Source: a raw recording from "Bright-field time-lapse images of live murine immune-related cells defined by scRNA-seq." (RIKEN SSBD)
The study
The depositors filmed single live mouse cells in bright field (Nikon Ti2-E, 20x objective), then isolated each with an automated cell picker and assigned its type by single-cell RNA sequencing. One set covers three cell lines; the other, to which this movie belongs, covers primary peripheral blood mononuclear cells (CD4+ T, CD8+ T and B cells).

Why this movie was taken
It is one recording of many in a collection pairing live images with sequencing-defined cell types, and was not chosen for any event. It follows one primary CD4+ T cell. There is no fluorescent marker: grey levels are optical contrast and depend on focus. One focal plane, 30 frames, 1 min apart, 0 to 29 min. The field is a 32 x 32 µm crop, enlarged 4x (bicubic) from 100 x 100 px to 0.08 µm per pixel, with fixed contrast and no frames dropped or averaged. The crop appears re-centred on the cell in each frame (inferred), so travel cannot be read and other objects may shift. Any other cell in view is of unknown type. No treatment or stimulus is recorded; medium, temperature and substrate are unknown.

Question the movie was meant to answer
What do the outline, size and internal texture of this cell look like over 29 minutes, and do they change?

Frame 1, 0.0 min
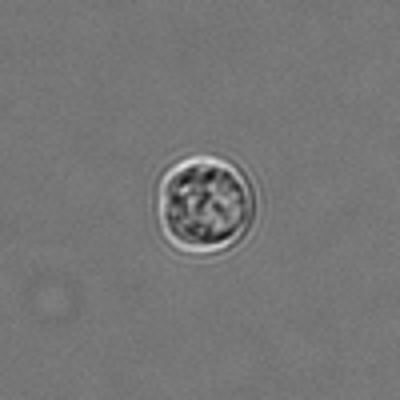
This CD4+ T cell is sitting as a compact, rounded lymphocyte with no polarity. It measures roughly 7 to 7.5 µm across, within the range of a small, non-blast mouse lymphocyte, and its outline is smooth apart from a slightly flattened flank. No leading edge, uropod or bleb is visible.

In resting T cells generally, a large nucleus packed with condensed chromatin fills most of the volume, leaving a thin cytoplasmic shell with a few mitochondria. Cortical actomyosin, tethered to the membrane by ERM proteins, holds the cell round and keeps its short microvilli in place. Chemokine or antigen-receptor signals can loosen that cortex and drive polarisation within minutes; activation enlarges the cell only over many hours.

The coarse dark and light patches inside probably combine chromatin clumps with organelles near the nuclear surface. Without a label, no nuclear boundary can be assigned, and focus affects their contrast. The unbroken edge and structured interior suggest an intact cell, though they do not prove viability.

With no recorded stimulus and no cell touching it, the movie asks how stable this state is: whether the cortex stays round, whether volume holds, and whether the internal structures rearrange over 29 minutes. Travel cannot be judged, because the crop follows the cell.

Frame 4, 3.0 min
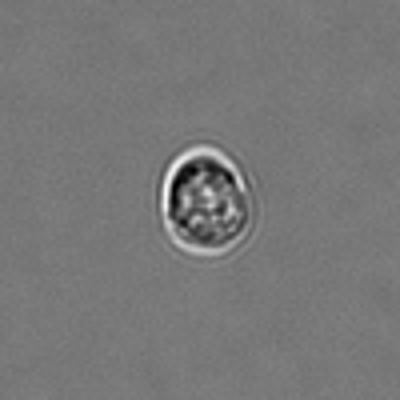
The T cell has left its round outline and become egg-shaped, about 8.5 to 9 µm long and 7 µm wide, narrowing toward one end. It was still nearly round at 2 min, so the change took a minute or less, far too fast for growth. A shape change this quick probably reflects uneven cortical actomyosin: tension relaxing at one end, or contraction around the flanks, pushes the contents along one axis. That could be the start of polarisation, but no thin lamellipodium or uropod has formed, so front and rear cannot be assigned. Alternatively, an already oval cell may have rolled to show its longer profile.

The interior also rearranged every minute, and no single patch can be followed throughout. Rolling, nuclear rotation, organelle movement or focus could each do this. The rim is faint on one flank, but it was already faint there at 1 min, so that is not a new change in the cell. The edge stays unbroken and without blebs, and one projected outline cannot show whether volume changed.

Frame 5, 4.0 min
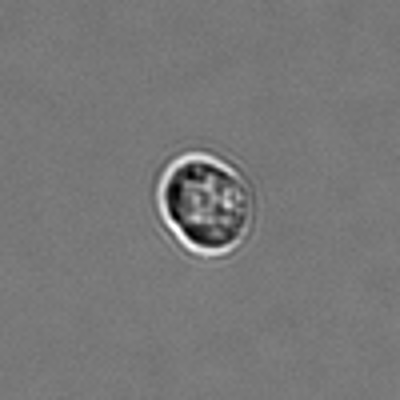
The T cell is still deforming, but it has not lengthened further along the axis it took a minute ago. The narrowed end has broadened, the long axis has tilted, and the cell is now a blunt oval of about 8.5 by 7 µm. One flank has dented slightly inward and the flank roughly opposite has flattened. Rolling could tilt the axis, but would explain the new dent only if it had been hidden before, so this modestly favours active reshaping. Actomyosin is probably pulling in locally on the flanks while contents shift toward the ends; a shallow waist of this kind can precede polarisation in lymphocytes, or simply relax.

The direction has not held for even two minutes, which argues against a stable front-rear axis so far, and neither end carries a lamellipodium or uropod. The interior has rearranged again, with no patch traceable. The rim is faint on the same side as in earlier minutes, so uneven lighting or focus probably explains it, though a thin protrusion there could be missed.

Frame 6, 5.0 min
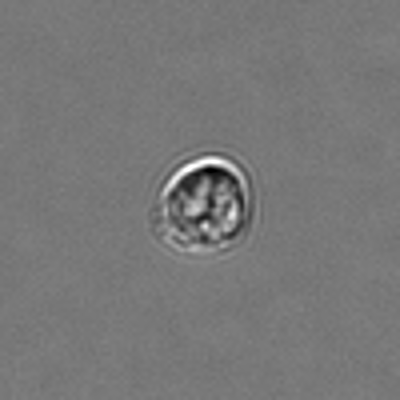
The T cell has lost its waist and drawn back into a blunter shape, roughly 7 to 7.5 µm across apart from a fringe, so the constriction seen a minute ago did not lead to stable elongation. Its margin is now strongly asymmetric. One half keeps a smooth, sharply refracting edge, while along the flank that was dented the thick rim has given way to a faint, uneven fringe up to about 1 µm wide, outside the denser cell body.

That fringe is the first candidate for a thin protrusion. It lies on a flank whose rim had been bright in every earlier minute, away from the side that has looked faint since the start, so a real change at this place is more likely. Rac- and Arp2/3-driven actin branching can push out such ruffles in T cells within a minute, probably where the cortex has just relaxed. Tilting or rolling could also put that edge out of focus. A persistent fringe would favour a protrusion.

The interior is again reorganised, now with dark clefts between lighter patches. This fits a roll, or nuclear and organelle movement.

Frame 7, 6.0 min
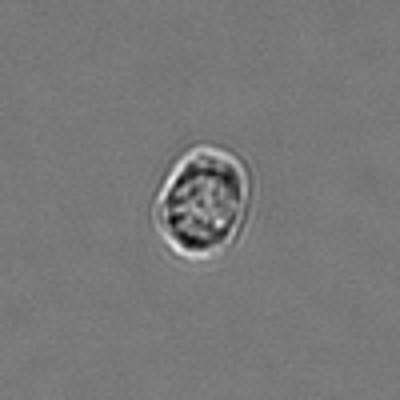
The T cell has elongated again, within a minute of rounding up, to roughly 9 by 7.5 µm. Repeated lengthening and shortening suggests a cortex whose tension keeps shifting, probably through local actomyosin contraction and relaxation, rather than one committed step into polarity. An oval cell turning over could give the same alternation. But the outline is now angular, with a nearly straight flank between blunt corners, which rolling of a smooth oval would not easily produce.

The broad fringe did not persist. A sharp rim has replaced most of it, leaving only a shallow pale bulge at one flank corner, so it was either a ruffle retracted within a minute or an edge out of focus. The more even rim around the cell favours some tilt or focus change.

At one end, a paler cap about 1 µm deep now separates the rim from the darker contents. It may be cytoplasm that the nucleus does not fill, but no lamellipodium extends from it. The interior has changed to finer patches, still untraceable.

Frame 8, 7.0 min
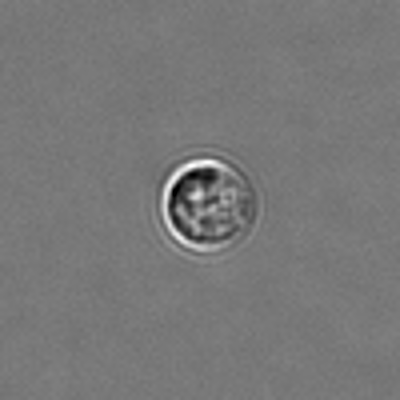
The T cell has rounded up again within a minute, going from an angular oval to a nearly perfect circle about 7.5 µm across, close to its starting size. The straight flank, corners and shallow bulge have all gone, so none of those deformations was a lasting step into polarity. The simplest active explanation is that cortical actomyosin tension has evened out, letting the surface pull back toward a sphere. The speed is plausible: naive human T cells expelled from a micropipette typically regain their round shape in 1 to 2 min under cortical tension (PMC10225623). An elongated cell tipping onto its end would also look round, and the diameter does match its earlier short width, so rolling remains possible. The projected area fell by roughly a seventh, which either reading explains without any loss of volume.

The contents look lopsided, dark beneath the sharply refracting side and paler beneath the faint opposite third. That faint side has been the same one through most of the recording so far, while the shape changed repeatedly. Uneven lighting therefore probably contributes much of the contrast, and it is weak evidence for nucleus-poor cytoplasm there. No protrusion extends from it.

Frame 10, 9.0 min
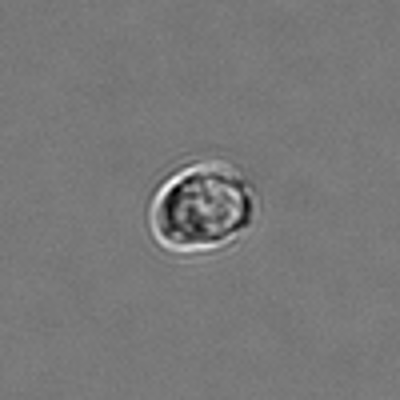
The T cell has broken its symmetry again. It stayed round, about 7 to 7.5 µm across, through 8 min, then within a minute became a lopsided oval of roughly 8.5 by 7 µm. One flank is nearly straight and the other slightly indented, so local actomyosin contraction probably squeezed the contents along one axis. Rolling could show a longer profile, but the indentation is harder to explain that way.

The dense contents now sit off-centre. They press against the narrower end, while a pale crescent up to about 1 µm deep separates them from the rim at the broader end. This resembles the cap at 6 min and may be cytoplasm left as the nucleus shifts, though no nuclear boundary can be assigned.

A faint fringe also lies outside the dense body along one shoulder, like that at 5 min. A small ruffle or shallow bulge is plausible, as is a defocused edge. Front and rear remain unassignable.

While the cell was round, one light patch beside the dark material probably persisted; by 9 min it is untraceable.

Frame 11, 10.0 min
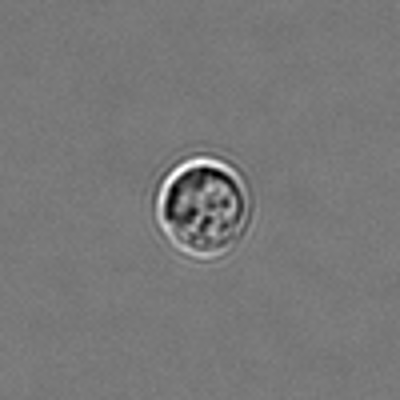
The T cell has pulled back toward a sphere again, going within a minute from a lopsided oval to a smooth, rounder outline of about 8 by 7 µm. The indentation, straight flank and shoulder fringe have all gone. As at 5 and 7 min, elongation was followed quickly by rounding, so the cortex probably deforms locally and then recovers rather than building a stable front and rear. A view closer to end-on after rolling remains possible, and the fringe was again too brief to separate a ruffle from a defocused edge.

A dark arc lines about two-thirds of the rim, while the remaining end is paler and finely granular. That end could be organelle-bearing cytoplasm beside an off-centre nucleus. However, the rim has been fainter on much the same side throughout, so uneven lighting may create a good part of this pattern, and it need not be a lasting feature of the cell.

Several separate dark spots, just under 1 µm across, now stand out inside. Mouse nuclei generally contain compact heterochromatin clusters of about this size, though mitochondria or focus could explain them too. None can be matched to structures a minute ago.

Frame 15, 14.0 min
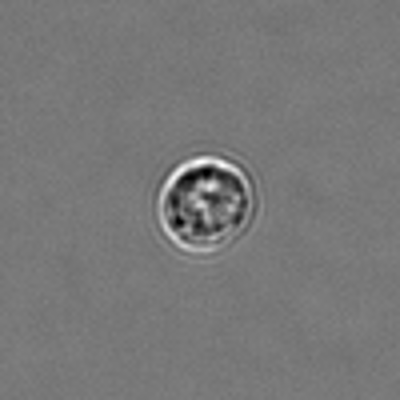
The T cell mostly held its rounded state over these four minutes, staying about 7 to 8 µm across, but its contents turned. Between 11 and 12 min the internal pattern rotated as a unit by roughly 50° within the plane of view, while the outline stayed almost round. This is the first direct sign of turning. Either the whole cell rolled about the viewing axis or the nucleus turned inside it; a round outline cannot tell these apart. Since the pattern moved together, turning rather than rearrangement of separate organelles explains this minute.

At 13 min one side tapered briefly to a blunt, ragged tip, and by 14 min the taper had gone. Locally weakened cortex or branched actin could push out such a ruffle, and actomyosin could draw it back. The rim was faint over this side at 12 min too, but it has been faint there for most of the recording, so that fading adds little support. A leading edge is not established.

The contents now form dark patches around much of the periphery, with a narrow pale crescent at one margin. The cell has returned to no clear polarity, with no sign of growth.

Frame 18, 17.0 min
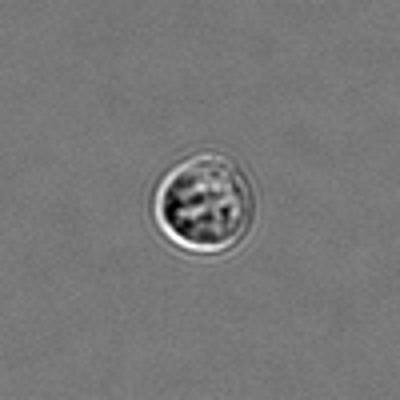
The T cell stayed round, about 7.5 µm across, through 16 min, then within a minute pushed out a broad, shallow bulge that gives it a blunt teardrop shape. Beside the bulge one flank has straightened. Pressure from cortical contraction pushing cytoplasm through a weaker patch, or branched actin, could produce this; the granular filling makes a clear, organelle-free bleb less likely. The bulge's rim is faint, although it was bright there in earlier minutes, so this part of the surface has really changed shape or height. A faint second contour along the adjoining flank may be a membrane fold or an overlapping, defocused edge.

The pale zone had dimmed one lower margin at 15 min and formed a crescent there at 16 min, but now lies almost opposite, in the bulge. A cap of nucleus-poor cytoplasm carried round by turning could do this, but so could new cytoplasm entering the bulge, and no internal pattern can be followed across this minute to show a turn. Dark material under the bright side of the rim recurs in most frames and is probably partly an effect of lighting. No stable front is established.

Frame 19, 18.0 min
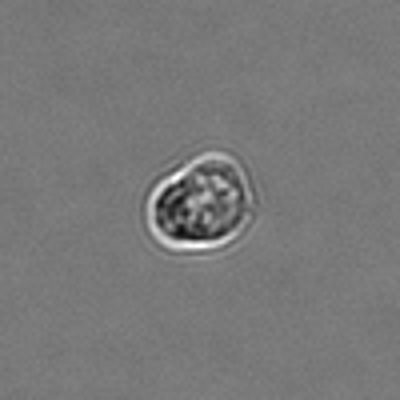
The T cell has kept its bulge and sharpened it into a rounded lobe, so this deformation has outlasted a single frame. The flank beside it, straight a minute ago, now dents inward, and the opposite side of the cell has flattened; the whole is about 8.5 to 9 by 7 µm. Actomyosin is probably tightening locally at the dent and pushing contents into the lobe, which is filled with pale granular material right up to its margin. That again argues against a clear bleb.

The bulge and straightened flank deepened in nearly the same place. Reshaping therefore explains this minute better than a large roll, although the fine texture is still untraceable. The darkest contents remain away from the lobe, but that side has looked darker through much of the movie, so this is weak evidence that they stayed put.

The faint second contour has given way to a small pointed corner where the rim breaks. A membrane fold or tiny protrusion could do this, as could the uneven contrast that usually weakens the rim there. It is too small to call a uropod, and no thin leading edge is visible.

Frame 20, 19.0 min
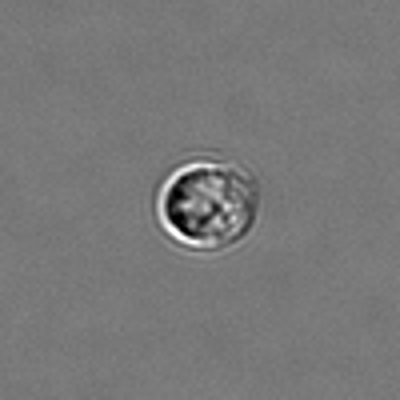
The T cell no longer shows its lobe and has become rounder within a minute, to about 8 by 7 µm, losing the dent and the flattened side with it. A bulge that took about two minutes to form therefore collapsed, or tipped out of profile, in one or less. Relaxation of the local constriction, with cortical tension drawing the contents back, would explain a collapse. Either way it is another reversible deformation and not a lasting front.

The margin where the rim had only a small break is now weak along about a third of the outline. Much of that stretch is the side that has been faint for most of the recording, but the loss now reaches the shoulder next to the former lobe, where the rim is usually stronger. Short parallel streaks cross that shoulder; they could be membrane folds or a low ruffle left as the lobe emptied, but fringes from a tilted, defocused edge would look similar.

Pale granular contents lie beneath the weak margin and dark material lines the opposite side. This recurs with the same orientation at 7 min, so it may be lighting as much as an off-centre nucleus, and no nuclear boundary is visible.

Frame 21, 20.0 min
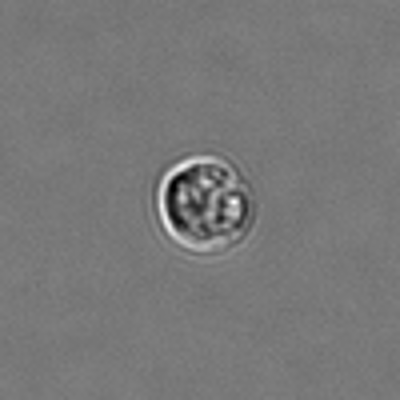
The T cell has stayed compact, about 7.5 µm across, but its weak margin is now organised into a small rounded lobe, roughly 2.5 by 4 µm, set off from the body by a notch. The notch lies on the shoulder where the parallel streaks were, and a pale curved band runs inward from it around the lobe's base. That makes a membrane fold a better reading of the streaks, though the two cannot be linked directly. Local actomyosin tightening may have drawn the surface into a furrow while cytoplasm filled the lobe.

The lobe holds pale patches and dark spots, so it is not a clear bleb; it could also be a bulge partly overlapping the body. It may be a new lobe, or the 18 min lobe coming back into profile on a neighbouring part of the surface.

Dark material still lines the opposite, sharply refracting side, but that shading has kept the same orientation while the shape changed, so it cannot show whether the cell rolled this minute. No leading edge or uropod is evident.

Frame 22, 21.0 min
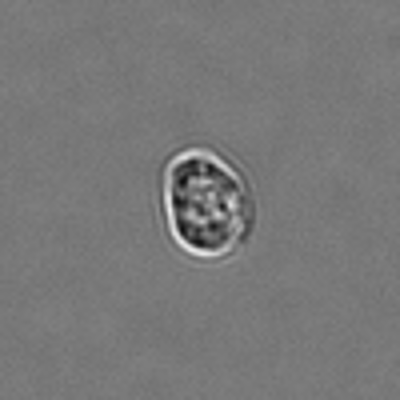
The T cell has elongated again to about 9 by 7 µm, and the lobe with its notch and inner furrow has disappeared within a minute. In its place, on the same side, a thin, nearly featureless crescent about 1 µm deep and 4 µm long lies outside the granular contents, where the sharp rim breaks off. The cell may have drawn the lobe's contents back into the body and left a thin, organelle-poor sheet, as branched actin would support. A shallow bleb or the lobe partly tipped out of focus would look similar.

The crescent is a weak protrusion candidate, because it lies on the side whose rim has been faint for most of the recording. A similar smooth crescent lay there at 1 min, when the cell was round and no lobe had been seen. The body also lengthened across the crescent's direction, with its opposite flank straightening, unlike a T cell stretching behind a leading edge. No uropod is evident.

The dark arc has broken into patches around the periphery, so the contents moved or the cell tilted.

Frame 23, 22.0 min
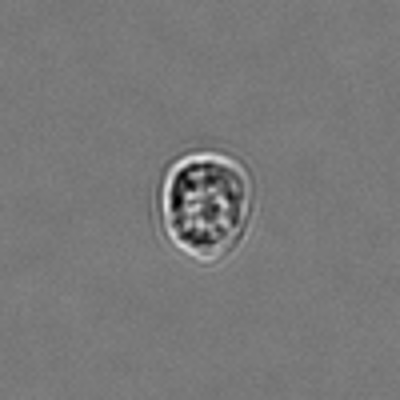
The T cell has lost its thin crescent within a minute and now tapers to a blunt tip at a neighbouring end that was smoothly rounded before, giving a teardrop of about 8.5 by 7 µm. The crescent was therefore another short-lived protrusion, or an edge that has come back into focus, and it did not grow into a leading edge. The straight flank opposite it has also rounded out.

The dense contents stop short of the tip, leaving a pale pocket under 1 µm deep. Cortical tightening on the two sloping flanks could squeeze cytoplasm into such a pocket where the bulky nucleus does not fit. Alternatively, the crescent may have shifted round to this end as the cell turned, though nothing inside can be followed to show it. The rim is thin and partly doubled between the two sites, but it has been thin along that side in most frames. The tip is too small and too new to call a uropod.

Dark patches still line much of the periphery, but none can be matched securely to the last frame.

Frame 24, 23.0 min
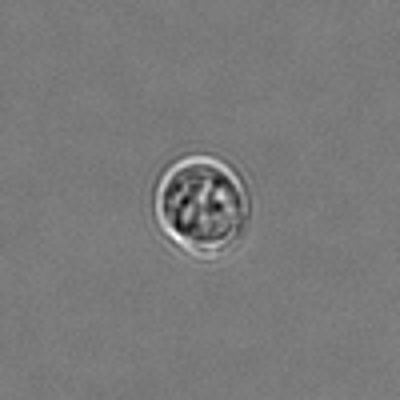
The T cell has rounded its main body to about 7.5 µm across, while the pointed tip of a minute ago has spread into a shallow, blunt cap at the same end. The dense contents now finish at a smooth inner contour. A pale, nearly featureless crescent up to about 1 µm deep and 4 to 5 µm wide lies beyond it, joined on one side to a straightened flank, and the rim breaks off on the other side.

Because the pale pocket widened in place while the body relaxed, it could be a real cytoplasmic protrusion. It might be a thin actin-driven sheet, or a shallow bleb where membrane has lifted from the cortex, the inner contour then being the body's edge. A tilted cell with edges at two heights would also show this double rim, and part of the cap adjoins the side where the rim is usually faint, so the two readings cannot be separated.

The interior has changed to a few distinct dark spots and elongated pale patches. None is securely traceable, so some turning may have accompanied the reshaping. The cap is not yet a lasting front, and there is no opposing uropod.

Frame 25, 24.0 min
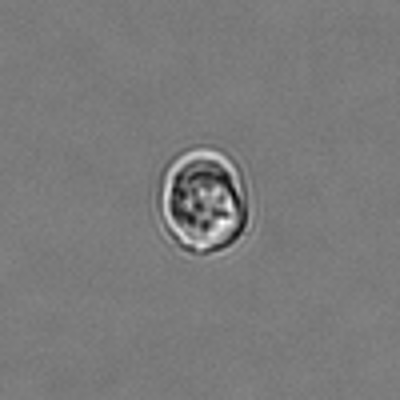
The T cell has elongated again within a minute, from a round body with a cap to an oval of about 8 to 8.5 by 7 µm, narrower at the end away from the former cap. The cap and the smooth contour beneath it have gone, leaving a single margin there, so the cap did not mature into a leading edge. One flank is straightened and slightly pinched above a broader shoulder, where actomyosin may be tightening locally.

Along that shoulder and around the former cap end, the rim has reversed from light to dark, with a pale band just inside. This side has usually had a faint rim, but the dark edge is now much stronger than usual. In bright field this suggests that the edge lies at a different height from the rest, so the cell has probably tilted or bulged on that side. This strengthens the two-height explanation for the double contour at 23 min.

At the narrower end, a dark internal arc now sits about 1 µm inside the rim. It could be the nuclear margin with cytoplasm beyond, or a surface fold, but focus prevents a choice.

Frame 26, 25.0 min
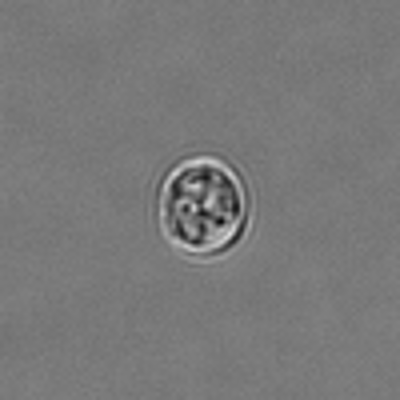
The T cell has relaxed back toward a sphere, shortening within a minute from a pinched oval to a smooth outline of about 8 by 7 µm. The straightened flank and its pinch are gone and the narrow end has broadened, as expected if local cortical tension evened out, though a more end-on view could contribute.

Along the former shoulder, a pale rim has returned with a thin dark crescent outside it, about 0.5 µm deep. That part of the surface may still bulge slightly or lie at another height. But the rim has often been abnormal on this side, and the bright rim has dimmed around the whole cell this minute, so a change of focus probably contributes. The crescent is too thin to identify as a lamellipodium.

The dark internal arc has disappeared, and mottled contents now reach close to the rim nearly all round. The contents may have turned, or the nucleus may have shifted. Compact dark spots, one ringed by a pale halo, could be chromatin clumps or organelles; none matches the last frame securely. The cell shows no stable polarity.

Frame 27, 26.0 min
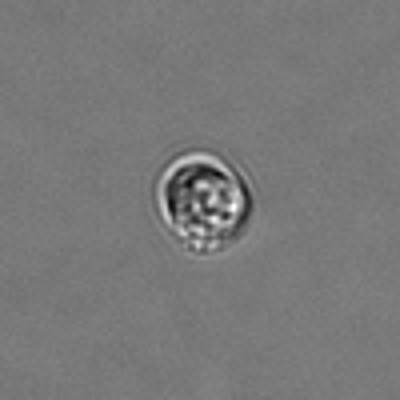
The T cell has pushed out a small, granular bulge at one end within a minute, while most of its body stays rounded, about 8 by 7 µm overall. The thick rim breaks off there, and fine pale and dark grains continue into a lobe roughly 3 µm wide and 1 µm deep. Those grains suggest organelle-bearing or ruffled cytoplasm, not a clear bleb or smooth lamellipodium. Cortical contraction may have pushed it through a weak patch.

Unusually, the interior can be followed from the last frame. Two compact dark spots, a bright spot beside one of them and an elongated pale patch all keep nearly the same arrangement, with at most about 10° of turn. The contents therefore stayed largely in place while the edge changed, which argues against a large roll and makes this one of the better cases for local reshaping. A modest tilt could still defocus this end.

The dark crescent now runs along the adjoining flank, thicker and further from the lobe, on the side where the rim has usually been weak. It has shifted or spread, and a bulge or an edge at another height could cause it. No uropod has formed.

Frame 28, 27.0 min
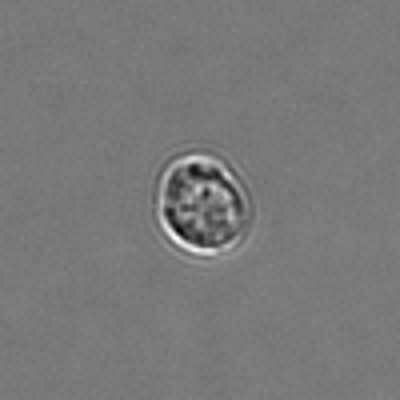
The T cell has lost its granular bulge within a minute: a sharp, continuous rim lined with dark material now closes that end. The overall length has changed little, at about 8 to 8.5 by 7 µm, so the cell may have broadened the lobe by filling it with contents as the local constriction relaxed. Equally, this end may have tilted back into focus, since a tilted edge could have looked granular.

The adjoining flank is now straight, and the dark crescent outside it has given way to a thin pale rim with a dark band inside, again suggesting a change of edge height. The rim stays weak at the corner between this flank and the former bulge, on the side where it is usually faint.

The interior is smoother, with one isolated dark spot, and the spots and patch that had held their places a minute ago cannot be followed. Tilting, turning out of the plane or a change of focus could have hidden them. Neither a leading edge nor a uropod has formed.

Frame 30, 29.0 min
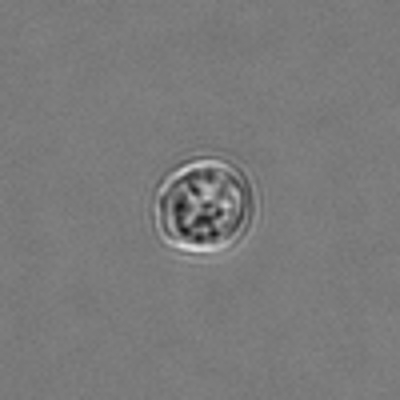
The T cell went through one more cycle of deformation and recovery. It stretched to about 8.5 to 9 by 7 µm by 28 min, tapering to a blunt corner beside the weak margin, with a dark internal arc set back from the tip. A minute later it was rounder, about 7.5 to 8 by 7 µm. Local cortical tightening followed by relaxation would explain this, though tipping toward an end-on view would too.

A thin crescent, about 1 µm deep and 4 µm long, now separates the contents from the outer rim on a flank that usually has a single bright rim. It may be nucleus-poor cytoplasm, a shallow bleb or a thin sheet. The opposite margin also shows a double contour, and the bright rim is dim around the whole cell, so a focus change or edges at different heights remain possible. The dark clumps have regrouped and cannot be traced.

Over 29 minutes, the cell's outline and texture changed almost every minute, but its size returned repeatedly to near the starting value. It kept an unbroken edge and showed no lasting front, uropod, sustained growth or division. This suggests a mechanically restless, unpolarised lymphocyte. Its contents visibly turned once, by about 50° between 11 and 12 min; elsewhere bright field cannot separate turning from reshaping, or identify a trigger.

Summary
This CD4+ T cell behaved as a small, unpolarised lymphocyte that repeatedly deformed and recovered. In T cells generally, cortical actomyosin tension rounds the cell around a bulky nucleus; local contraction or weakening of that cortex lets contents bulge outward. That probably explains much of what happened here. Rounding within a minute is plausible, as naive human T cells released from a micropipette typically regain their round shape in 1 to 2 min (PMC10225623).

It began round, about 7 to 7.5 µm across, became egg-shaped by 3 min, and alternated between angular or oval and near-round forms through 10 min. It was mostly round from 10 to 16 min, apart from a brief taper at 13 min; between 11 and 12 min its internal pattern turned by about 50°. A bulge at 17 min became a rounded lobe beside a dented flank at 18 min, which was out of profile by 19 min. A smaller notched lobe (20 min), pale crescents (21 and 23 min) and a granular bulge (26 min) each vanished within about a minute. After stretching at 28 min, the cell was rounder again at 29 min. No lasting front or uropod formed.

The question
The movie answers this partly. The outline clearly changes: round at 0 and 7 min, lobed and dented at 18 min, capped at 23 min, and nearly round with a double contour at 29 min. Size shows no sustained trend; projected length varied from about 7 to 9 µm and ended near 7.5 to 8 µm, but one focal plane cannot give volume. A B cell from the same collection stayed almost circular for 29 min, so these outline changes are not inherent to the imaging; another CD4+ T cell deformed much more. Internal texture also changes almost every minute, from coarse patches at 0 min to separate dark clumps at 29 min. The contents could be followed securely across only two intervals: they turned together at 11 to 12 min and stayed largely in place at 25 to 26 min. Elsewhere, movement, turning and focus cannot be separated.

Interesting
1. The lobe at 17 to 18 min developed in nearly the same place beside a deepening dent, and at 26 min a granular bulge appeared while the contents stayed put. Both could be local actomyosin squeezing; I am moderately confident of active reshaping, but not of the mechanism. Imaging myosin and F-actin every few seconds, with and without blebbistatin, would test it.

2. The internal pattern turned by about 50° as a unit in one minute while the outline stayed round. I am fairly confident of the turn, but not whether the whole cell or only the nucleus turned. Labelling the surface and DNA would tell. By contrast, the recurring dark material opposite pale contents under a weak rim (7, 10 and 19 min) is poor evidence for an off-centre nucleus: the weak rim kept nearly the same orientation throughout, and three other T cells in the collection each kept a fixed orientation too, so uneven lighting probably causes much of it.

3. Thin pale crescents lay outside the contents at 21, 23 and 29 min. They could be shallow blebs, short-lived actin sheets or edges at two heights. Confidence that any is a protrusion is low, lowest at 21 min, where the rim is usually faint. Membrane and F-actin labels in z-stacks would distinguish them: actin should fill a sheet but be absent from a new bleb, as reported in Arp3-depleted T cells (PMC7028084).

